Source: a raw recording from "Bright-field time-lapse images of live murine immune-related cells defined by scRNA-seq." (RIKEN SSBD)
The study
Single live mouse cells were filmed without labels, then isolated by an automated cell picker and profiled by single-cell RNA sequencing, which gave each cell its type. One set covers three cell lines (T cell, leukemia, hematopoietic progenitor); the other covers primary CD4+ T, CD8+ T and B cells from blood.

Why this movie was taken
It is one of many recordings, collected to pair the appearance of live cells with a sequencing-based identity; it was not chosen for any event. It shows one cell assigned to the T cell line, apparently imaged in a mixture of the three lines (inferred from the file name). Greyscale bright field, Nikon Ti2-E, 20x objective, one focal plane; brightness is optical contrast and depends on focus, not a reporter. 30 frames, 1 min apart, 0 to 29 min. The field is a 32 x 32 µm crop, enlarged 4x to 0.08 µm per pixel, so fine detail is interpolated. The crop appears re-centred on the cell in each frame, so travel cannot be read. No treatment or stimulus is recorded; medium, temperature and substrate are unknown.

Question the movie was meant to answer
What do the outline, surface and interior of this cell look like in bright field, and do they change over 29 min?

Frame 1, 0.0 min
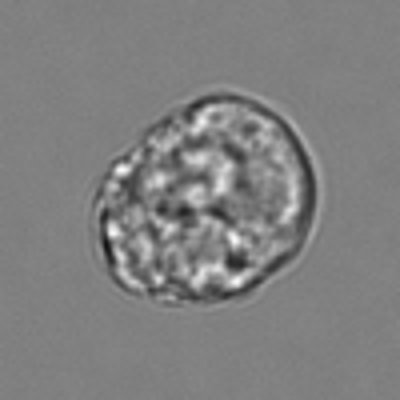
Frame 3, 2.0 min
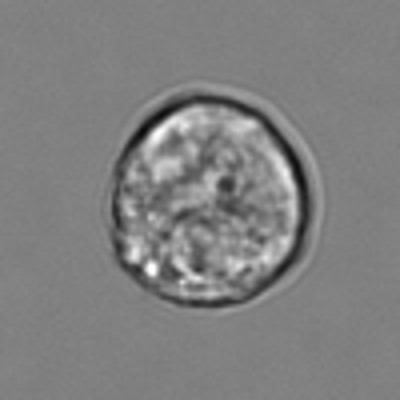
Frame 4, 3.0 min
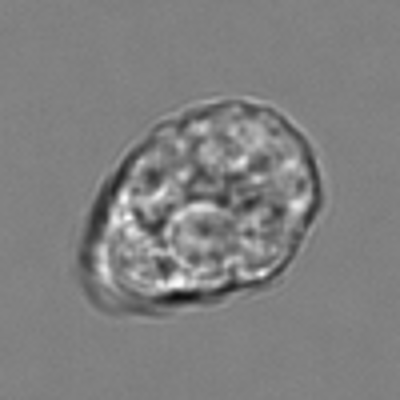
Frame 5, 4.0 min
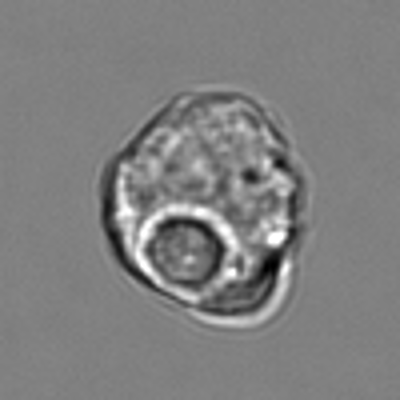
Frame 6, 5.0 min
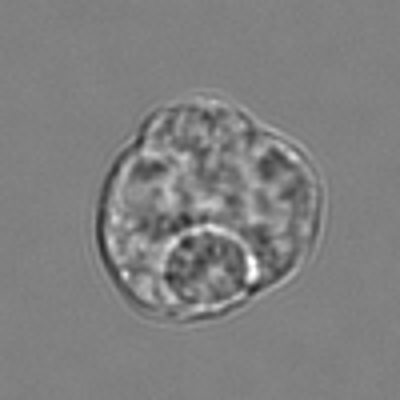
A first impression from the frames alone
A long-lived, sharply bounded internal body persists while the cell surface reshapes every minute. A closed ring of similar size recurs through 29 min (clearest at 4-7, 13-15, 17-18, 21-22 and 27-29 min), although lobes around it last only one or two frames. Its mottled interior and independent border fit a content-filled vacuole, an engulfed body or a nuclear lobe. The background predicts no such structure in a T cell line. Seen: ring, size and recurrence. Inference: that it is one internal object, and what it is.

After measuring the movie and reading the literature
A recurring round compartment inside a T-line cell
In one mouse T-line cell, a round compartment about 6 µm wide can be seen in 18 of 30 images over half an hour while the surface keeps changing shape; it may be an ordinary fluid-filled vacuole, but no dye was used and the optical test of its content came out mixed.

What cannot be tested comes first: there is no dye, fluid tracer or z-stack, so the nature of this body is inference, and the one optical test available is mixed.

Seen: one T-line cell shows a round, sharply bordered compartment, measurable in 18 of 30 frames, while its surface lobes come and go. A blind circle search passes in 12 of 30 frames against scrambled texture and again against real texture from three movies without a lasting ring. At hand-placed sites the ring is more circular than all 8 random cytoplasm sites in 18 of 18 frames. It measures 6.0 ± 0.4 µm, with a slight decline late in the movie that I cannot separate from focus. In about six frames it cannot be placed, so continuity as one object is inferred. Cropping and interpolation could not make a ring about 18 native pixels wide, although they limit fine detail.

What is it? The first reader took the mottling as contents. In this cell the interior is not distinctive: rougher than the median cytoplasm disc in only 5 of 17 frames, once nearly smooth. It is too small to be a lymphoid cell's main nucleus, and a larger rounded region is seen beside it in frame 25. The sister cell 11_50 has several ring bodies of different size beside a large rounded region, as vacuoles would look. In the most defocused frames body and cell edge have opposite contrast, the published sign of a watery vacuole (PMC11599563).

Evidence against: contrast is the same as the cell edge in 10 of 18 frames here and in 16 of 20 in 11_50, as for a denser body, unless it lies out of the focal plane. Position explains this in 11_50 (p = 0.002, serial frames) but not significantly here (p = 0.19). Early bodies in 11_50 are rougher than cytoplasm, which suits contents.

I therefore hold a fluid-rich vacuole at about 55%, an engulfed body or its remnant at 22%, and a nuclear lobe or micronucleus at 15%.

Ring bodies occur in 2 of 4 T-line cells and 0 of 2 leukemia cells: no type claim. The record mentions none and no paper was found. Large low-index vacuoles in cultured cells and macropinocytosis in T cells are known. New is only the occurrence in these lymphoid-line cells, in unknown medium. Interest is low.

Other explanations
(1) Engulfed apoptotic body or small cell, or the emptied or partly filled vacuole left by one, about 22%. For: independent rim, same-polarity contrast in half the frames, dark contents in early 11_50 frames, a possible slow decrease in size. Against: no entry or break-up seen; several bodies in 11_50; interior not rougher than cytoplasm in 12 of 17 main frames. (2) Nuclear lobe, micronucleus or large nucleolus, about 15%. For: same-polarity frames; no DNA dye. Against: a 6 µm sphere is about 110 µm³, about 5% of a cell with 241 µm² segmented area (arithmetic, round cell assumed), too small for a main nucleus; a larger rounded region is visible in frame 25 and in 11_50 frames 9-11, probably the nucleus but not stained. (3) Object above or below the cell, or a bleb seen end on, about 5%: it stays inside the outline wherever seen, but one focal plane cannot exclude it. (4) Texture, focus or processing artefact, about 3%. The crop, re-centring and 4x bicubic enlargement could not create a recurring 6 µm ring (about 18 native pixels wide), and nothing was averaged; fine rim width and interior grain are limited by interpolation, and defocus does alter rim contrast and apparent diameter. Both nulls reject chance texture.

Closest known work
Nearest: PMC11599563 (opened). Watery vacuoles in cultured 3T3, HeLa and chondrocyte cells, recognised in bright field by contrast inversion at defocus; 6 ± 4% of control 3T3 cells have one over 2 µm. Same: large round vacuoles seen without label. Differs: adherent non-lymphoid cells, mostly induced by hypotonic or low-chloride media. What is left as new: only that such a body is seen in lymphoid-line cells with no recorded treatment, in 2 of 4 T-line cells. Others: PMC6954116 (opened), T cells perform macropinocytosis, vesicles 0.2-1 µm, much smaller. PMC9630563 (opened), review: macropinosomes 0.2-10 µm, T cells included, so 6 µm is inside the general range; macrophage ones shrink within about 30 min, and a slight decline here is not excluded. PMC10669708 (opened), seemingly empty vacuole lasting hours after engulfment in senescent MCF7, occupying most of the cytoplasm; a lead for rival 1. Search result only, not opened: PMC7932860 (lymphocyte vacuolation in CLN3 disease), PMC3118192 (methuosis).

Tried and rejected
First circle search with small radii locked onto granules and passed in every movie; replaced by larger radii with two nulls. Automated rim correlation returned NaN; replaced by banded edge means and signed steps. Seed null for 11_50 crashed for lack of control sites, so 11_50 rests on the blind search and on sight. My earlier wording 'no systematic growth, stable size' is withdrawn: measured size declines slightly. 'Mottled interior means contents' is rejected for the main movie, but early 11_50 frames go the other way. That the 11_50 body moves from margin to centre is not claimed: frame 13 shows two rings, so they may be different bodies. Refractive index sign and absence in leukemia cells (n = 2) are not claimed.

